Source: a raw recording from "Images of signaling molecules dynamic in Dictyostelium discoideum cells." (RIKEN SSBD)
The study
Confocal time-lapses of starved Dictyostelium amoebae were collected to compare where and when two chemotaxis signals, soluble guanylyl cyclase (sGC, which makes cGMP) and the lipid PIP3, appear at the cell membrane, in spontaneously migrating cells and in cells given the chemoattractant cAMP as a gradient, step or pulses.

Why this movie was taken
It shows gc-null cells (both guanylyl cyclase genes deleted, AX3 background), starved 5-7 h, expressing GFP-tagged sGC with the Asp1106Ala mutation, which cannot make cGMP. A companion recording uses wild-type sGC-GFP. Grey shows the GFP-tagged protein, in one panel with no printed clock. Cells on glass were pretreated with 4 mM caffeine to block their own cAMP production. A sustained, uniform step of 100 nM cAMP is given during the recording; its time is not logged and is estimated at about 30-33 s (frames 11-12, counting from 1). There are 51 frames, 3 s apart, 0 to 150 s, at 0.254 µm per pixel. Each is a single confocal plane, lightly smoothed, with fixed contrast (gamma 0.7) and no bleach or drift correction, so anything outside the plane is missed.

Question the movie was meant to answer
Does the distribution of catalytically dead sGC within the cells change after a uniform cAMP step, and if so where, when and for how long?

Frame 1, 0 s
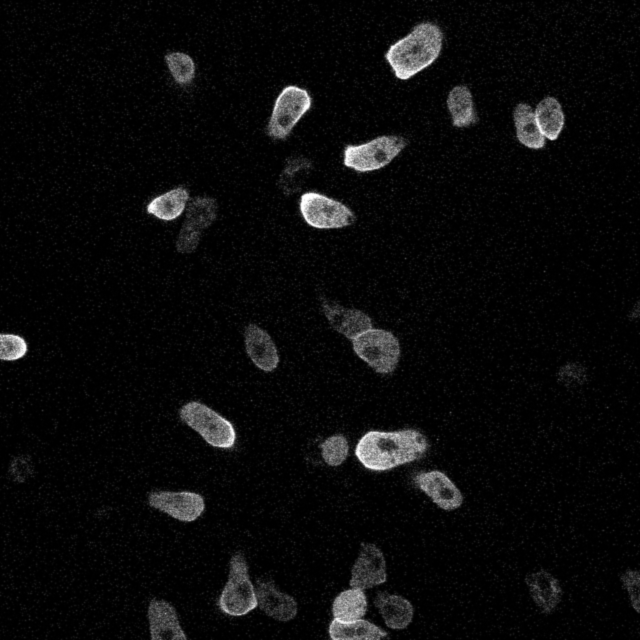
These are starved, aggregation-competent Dictyostelium amoebae, which normally read extracellular cAMP through the receptor cAR1 and its G protein. That pathway activates guanylyl cyclases, and in earlier work the resulting cGMP promotes myosin II assembly at the cell's rear and sides. Soluble GC is also known to shuttle between the cytosol and the F-actin-rich cortex, particularly at leading edges. Here both cyclase genes are deleted and the GFP-tagged sGC is catalytically dead, so the cells should make no cGMP. Any relocation must therefore be driven by upstream signals or the cortex, without cGMP feedback. Caffeine limits the cells' own cAMP relay, so the coming uniform step should be the main cue, and it carries no directional information.

Before that step, the cells are already polarized: many are elongated, with a broad end and a tapered one. Dead sGC fills the cytosol, leaves a rounded dark area that is probably the nucleus, and in the brighter cells lines the cortex most strongly around the broad end, fading toward the taper. That end is probably the front, though one frame cannot show direction. The broad ends face different ways, which argues against a shared gradient. Thus sGC can concentrate at the cortex without making cGMP. Brightness differences between cells probably reflect expression level or focal height.

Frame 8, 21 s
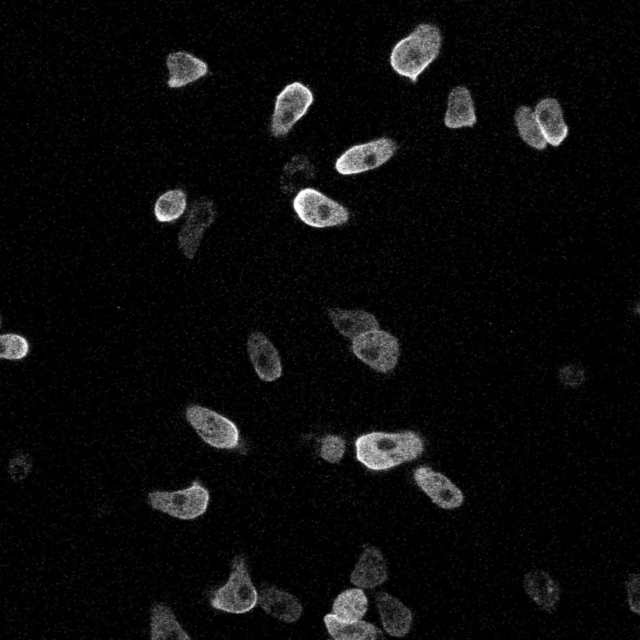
Still before the estimated cAMP step, the amoebae are crawling spontaneously, and their movement now supports the guess that the broad, sGC-lined end is the front. Several bright cells advance this end over the 21 s while the tapered end is drawn in behind. Because these fronts head in different directions, the polarity is probably set inside each cell by Ras, PI3K and actin activity rather than by a shared gradient.

Dead sGC is also enriched at the cortex of several short-lived protrusions: one small cell pushes out first on one side and then another, and others sprout new corners. A cell beside a dim neighbour instead withdraws its bright pointed tip and rounds up, losing much of that local enrichment within seconds. So the cortical pool tracks protrusion and turns over quickly, without needing cGMP. Binding to fresh F-actin would explain this, but actin is not labelled. No change is synchronized across cells, so this is the baseline for the step.

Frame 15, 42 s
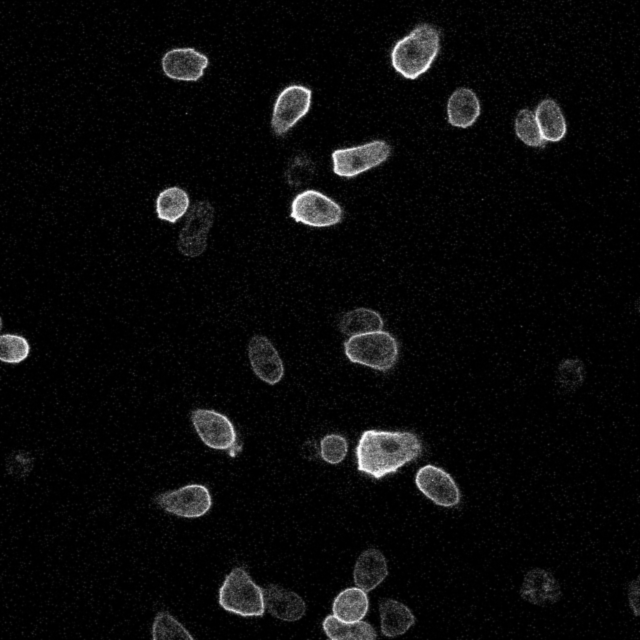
The amoebae now respond together to the uniform cAMP step: dead sGC moves from cytosol to cortex. At 30 s most still have a filled cytosol; by 36 s even cells that had almost no rim are outlined, and the rim persists at 42 s. As their interiors dim, the nucleus stands out less, pointing to redistribution of existing protein. The synchrony fits a step at about 30-33 s.

Recruitment spreads along the sides and toward the rear, as expected when cAR1 is engaged all around, but the old fronts often stay brighter and some tapered ends remain weak, so polarity is not fully erased. Several cells also draw in their tails and round up, while a few push out small corners.

Because these cells should make no cGMP, recruitment needs neither sGC's product nor its catalysis. In other work, cAMP triggers a rapid burst of cortical F-actin, which probably supplies the binding sites here.

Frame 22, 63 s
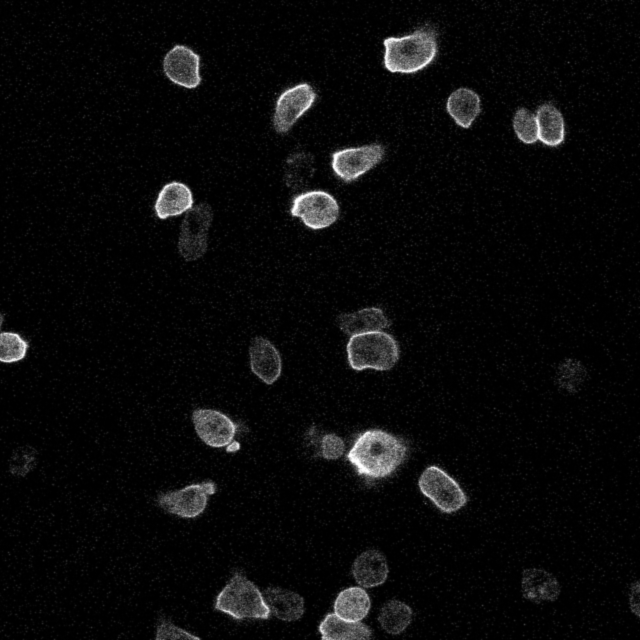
The amoebae now pass from a cell-wide response to a patchy one, although the cAMP is still there. Dead sGC is leaving parts of the cortex: the small round cell beside the brightest amoeba loses most of its sharp rim by 48-51 s, and several others keep only a weak outline on some sides. Their interiors brighten as the rim weakens, so this is release to the cytosol rather than bleaching. Release is only partial: across the field the rim-to-interior contrast falls from about 2.7 at 39-42 s to about 2.1 at 63 s, still above the 1.5 seen before the step.

What persists is often concentrated where cells push out. From about 54 s the cells become angular with little net travel, and bright sGC lines new corners, a side lobe and a small bud. In other work, F-actin after cAMP peaks within about 12 s, falls, and rises again at 20-25 s with pseudopod extension (PMC3795335), so fading and renewed actin sites could explain both release and local retention.

Neither strictly needs cGMP, but prompt release may. In the companion recording with active sGC, the rim appears at the same time yet is back near its pre-step level by about 48 s. Loss of cGMP, or of the intact catalytic site, therefore probably delays release here.

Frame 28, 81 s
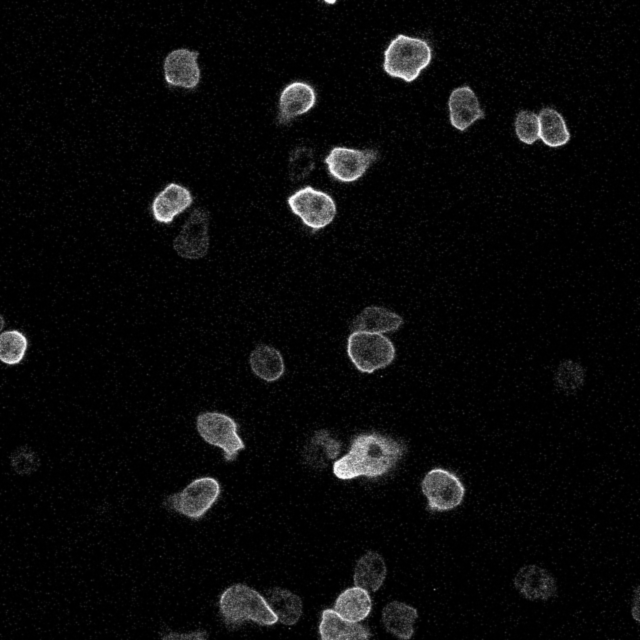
The amoebae are rebuilding local fronts under sustained cAMP, and dead sGC is redistributing with them. The brightest cell pushes a broad lobe from the corner that was already rich in sGC. It emerges at about 69-72 s and extends to 81 s, with the nucleus left behind. The lobe is bright through its interior as well as its edge, so sGC may be held in a dense actin meshwork, although membrane lying obliquely in the plane could add to this.

Another cell's side lobe widens into a rounded, sGC-lined end while its opposite taper stays dim, and two cells higher up show a similar bright-front, dim-tail pattern. Other cells remain outlined most of the way round, so release is still incomplete and uneven. Local Ras and actin feedback, not cGMP, probably picks these sites.

The bud noted at 63 s joins its neighbouring cell by 66 s, so it was probably that cell's protrusion, cut by the confocal plane.

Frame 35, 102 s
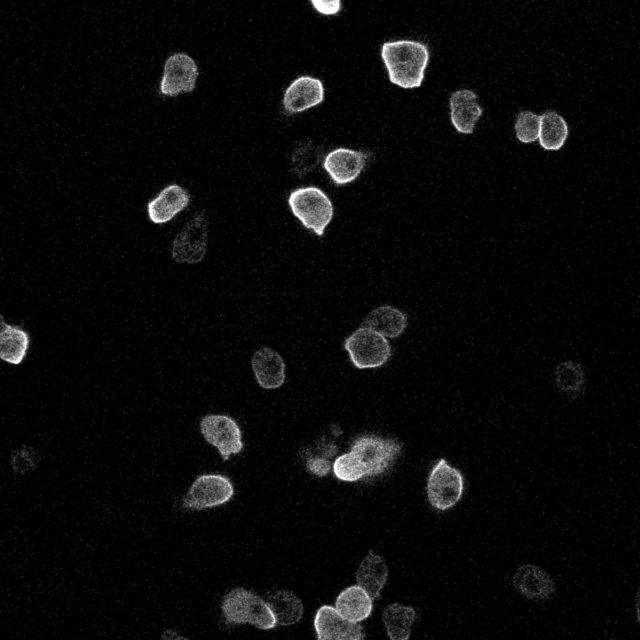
The amoebae remain in the local, protrusive phase of the response, and dead sGC follows each cell's own cortical activity with no second synchronized wave. In one bright central cell, a tiny bump at about 84 s grows into an sGC-lined point by 90-102 s. Another cell raises a pointed tip at 96-102 s on the opposite side from its earlier corner. New sites far from older ones suggest that cAMP acting all around leaves cells choosing fronts by internal Ras and actin competition.

A few cells regain net movement: one advances its sGC-lined end while drawing in its dim tail, probably by actomyosin contraction. The large bright cell that grew the lobe instead stalls, and the lobe rounds up, still sGC-rich, while its body blurs, probably shifting out of the plane.

Many cells keep a nearly complete rim about 70 s after the estimated step, so cortical retention does not require cGMP. Sustained cAMP alone does not explain it: under the same step, cells with active sGC in the companion recording lose the rim within about 15 s and show no broad rim again by 90 s. The missing cGMP or altered catalytic site probably removes a brake on cortical binding, though whether that brake acts on actin or on sGC itself is not reported here.

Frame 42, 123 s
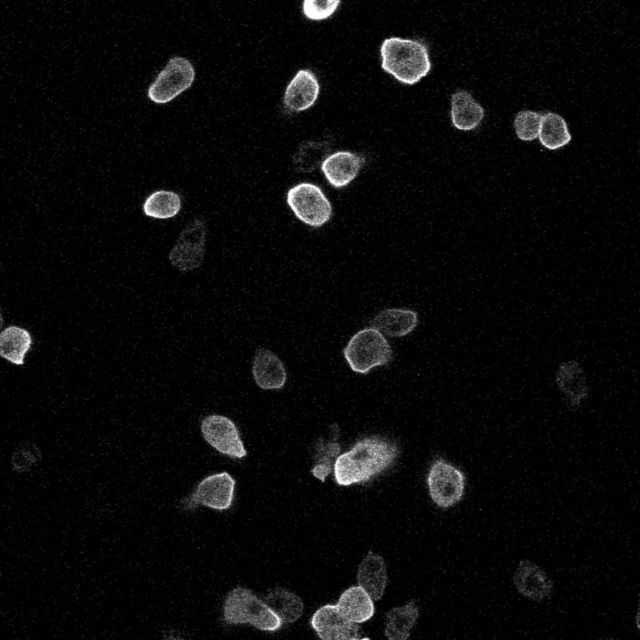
The amoebae are now sorting their competing protrusions: some points are withdrawn while other sGC-lined ends become working fronts. The bright central cell absorbs the point it had raised, which shortens from about 105 s and is gone by 120 s, and it keeps dead sGC around most of its cortex. The cell that raised a tip at 96-102 s also blunts it, but there the rim fades as the interior refills, and by 123 s its rim-to-interior contrast is close to its pre-step value. The nucleus stays sharp, so this is late release to the cytosol rather than loss of focus. The cell that had grown the bud has also returned near its pre-step contrast. Release therefore runs on each cell's own clock, from seconds to about 90 s after the step.

Elsewhere polarity is returning. The cell with an sGC-rich corner stretches steadily in that direction, a compact bright cell draws in its rear as its opposite end advances, and a dim cell elongates away from its neighbour. The large bright cell's lobe broadens and merges with its body, so its stall was temporary.

Fronts still point different ways, fitting uniform cAMP and internal Ras-actin competition. Where rims persist, actin binding sites are probably still being renewed.

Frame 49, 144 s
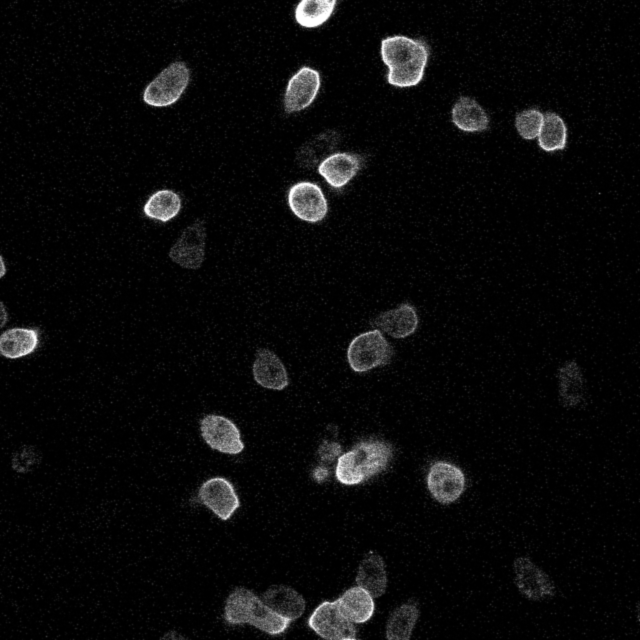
The amoebae keep reorienting under uniform cAMP without settling on a common direction, as expected when fronts are chosen by internal Ras-actin competition. One lower cell replaces its earlier angular front with an sGC-lined point on an adjacent side, while its faint tail largely disappears. Another near the edge of the field loses one corner and extends a different end. Others withdraw: a pointed cell blunts, and the bright central cell and another lower cell become rounder.

The large angular cell dents its outline in two places in turn. A lobe pushes up beside a dent at 126-135 s, and this dent smooths out by 141-144 s; meanwhile a second dent deepens on the opposite side from about 132 s and separates two lobes by 141-144 s. Competing protrusions, or contraction of the cortex between them, could make such dents. Dead sGC lines the second dent as brightly as the lobes but is weaker along the first, so retention is not confined to advancing membrane, yet not uniform either.

About 110 s after the estimated step, no second synchronized wave has appeared. Roughly half the cells keep a rim clearly above its pre-step contrast, while others are back near it, so prolonged retention without cGMP is common but not universal.

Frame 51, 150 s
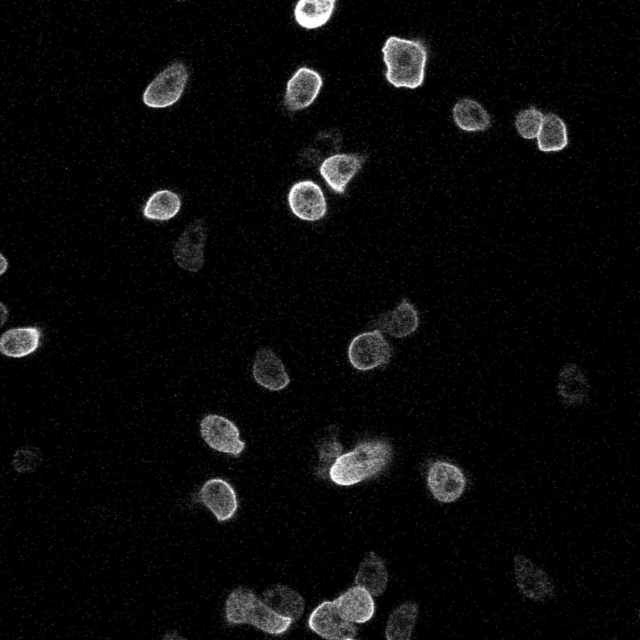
The amoebae are still making and reshaping local protrusions when the recording ends, about 120 s after the estimated cAMP step. The large angular cell fills in most of its remaining dent by 150 s, so the dent was a passing gap between protruding regions or a brief contraction, not the start of a split. The bright cell beside the small dim bodies advances its sGC-rich end against them, while two other cells extend new points and another narrows its corner into a small knob.

These fronts still face different ways, fitting internal Ras-actin competition under uniform cAMP. Dead sGC lines most of them, and roughly half the cells keep a rim above its pre-step contrast.

Over the movie, dead sGC thus moves to the cortex within seconds, is partly released by about 20-30 s after the step, and then declines slowly and unevenly: some cells return near their pre-step distribution while others hold a rim to the end. Since no cGMP should be made, upstream signals and probably F-actin binding suffice for recruitment. Active sGC in the companion recording leaves the cortex within about 15 s, so sGC's catalytic activity, probably through cGMP, appears to be needed for prompt release.

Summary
Starved Dictyostelium amoebae normally detect cAMP through cAR1 and its G protein, which signal to Ras, PI3K, actin and guanylyl cyclase. These cells should make no cGMP, so the movements of dead sGC report upstream signals and the cortex. From 0 to about 30 s, the amoebae crawl in different directions, with sGC in the cytosol and enriched at the cortex of broad leading ends. By 36-42 s, most cells are outlined as their interiors dim by about a third and several round up, in synchrony with a step at about 30-33 s. From about 48-63 s, release is partial and uneven, and cells become angular. From about 69 s to the end, cells raise, withdraw and replace local protrusions, many lined with sGC, and some regain polarity without sharing a direction. Roughly half the cells still hold a raised rim at 150 s; others have returned near their pre-step state. F-actin binding probably provides the cortical attachment, and internal Ras-actin competition probably chooses the fronts, but neither is labelled.

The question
Yes: dead sGC shifts from the cytosol to the cortex around most of the cell, often strongest at former fronts and weaker at some tails. The frames at 36, 39 and 42 s show this, compared with 0-30 s. The median rim-to-interior contrast rises from about 1.5 to 2.7 at 39-42 s, falls to about 2.1 by 57-63 s, and is still about 2.0 at 150 s, with no second synchronized wave. In the companion recording, active sGC rises at the same time but is back near its pre-step level by about 48 s. Catalysis is thus not needed for recruitment, but loss of it goes with release that is slow and incomplete, which suggests that cGMP, or the intact catalytic site, helps end the cortical response. The movie clearly answers whether and where; when and how long are limited because the step is not logged and recording ends before many cells have released. Only one recording of each form was compared, cell shape differs between them, and one confocal plane without bleach correction limits measurement.

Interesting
1. Former fronts often stay brighter than tails at 42 s despite uniform cAMP. Cells may keep a polarity memory, perhaps in cortical actin or Ras excitability. I am fairly sure of the pattern, less of the cause. Test by co-imaging Ras and F-actin reporters, with and without latrunculin.

2. Rim loss differs between cells under the same step: the small round cell loses most of its rim by 48-51 s, a cell with its nucleus in focus releases slowly and is back near its pre-step contrast by about 123 s, and others stay outlined to 150 s. Adaptation or actin renewal may vary, though expression level and focal height could contribute. I am confident of the variation and unsure of the cause. Test by measuring cortex-to-cytosol ratios in 3D against expression, and cortical turnover by FRAP.

3. Dead sGC outlasts active sGC at the cortex by more than 100 s in some cells. cGMP may feed back to remove binding sites, or the mutation may itself tighten binding. I am confident of the difference between these two recordings, less that it is general or due to cGMP. Test by co-expressing untagged active sGC with the dead GFP form, or supplying a membrane-permeable cGMP analogue: rescue of prompt release would point to cGMP. An F-actin marker would show whether the actin response itself is prolonged.

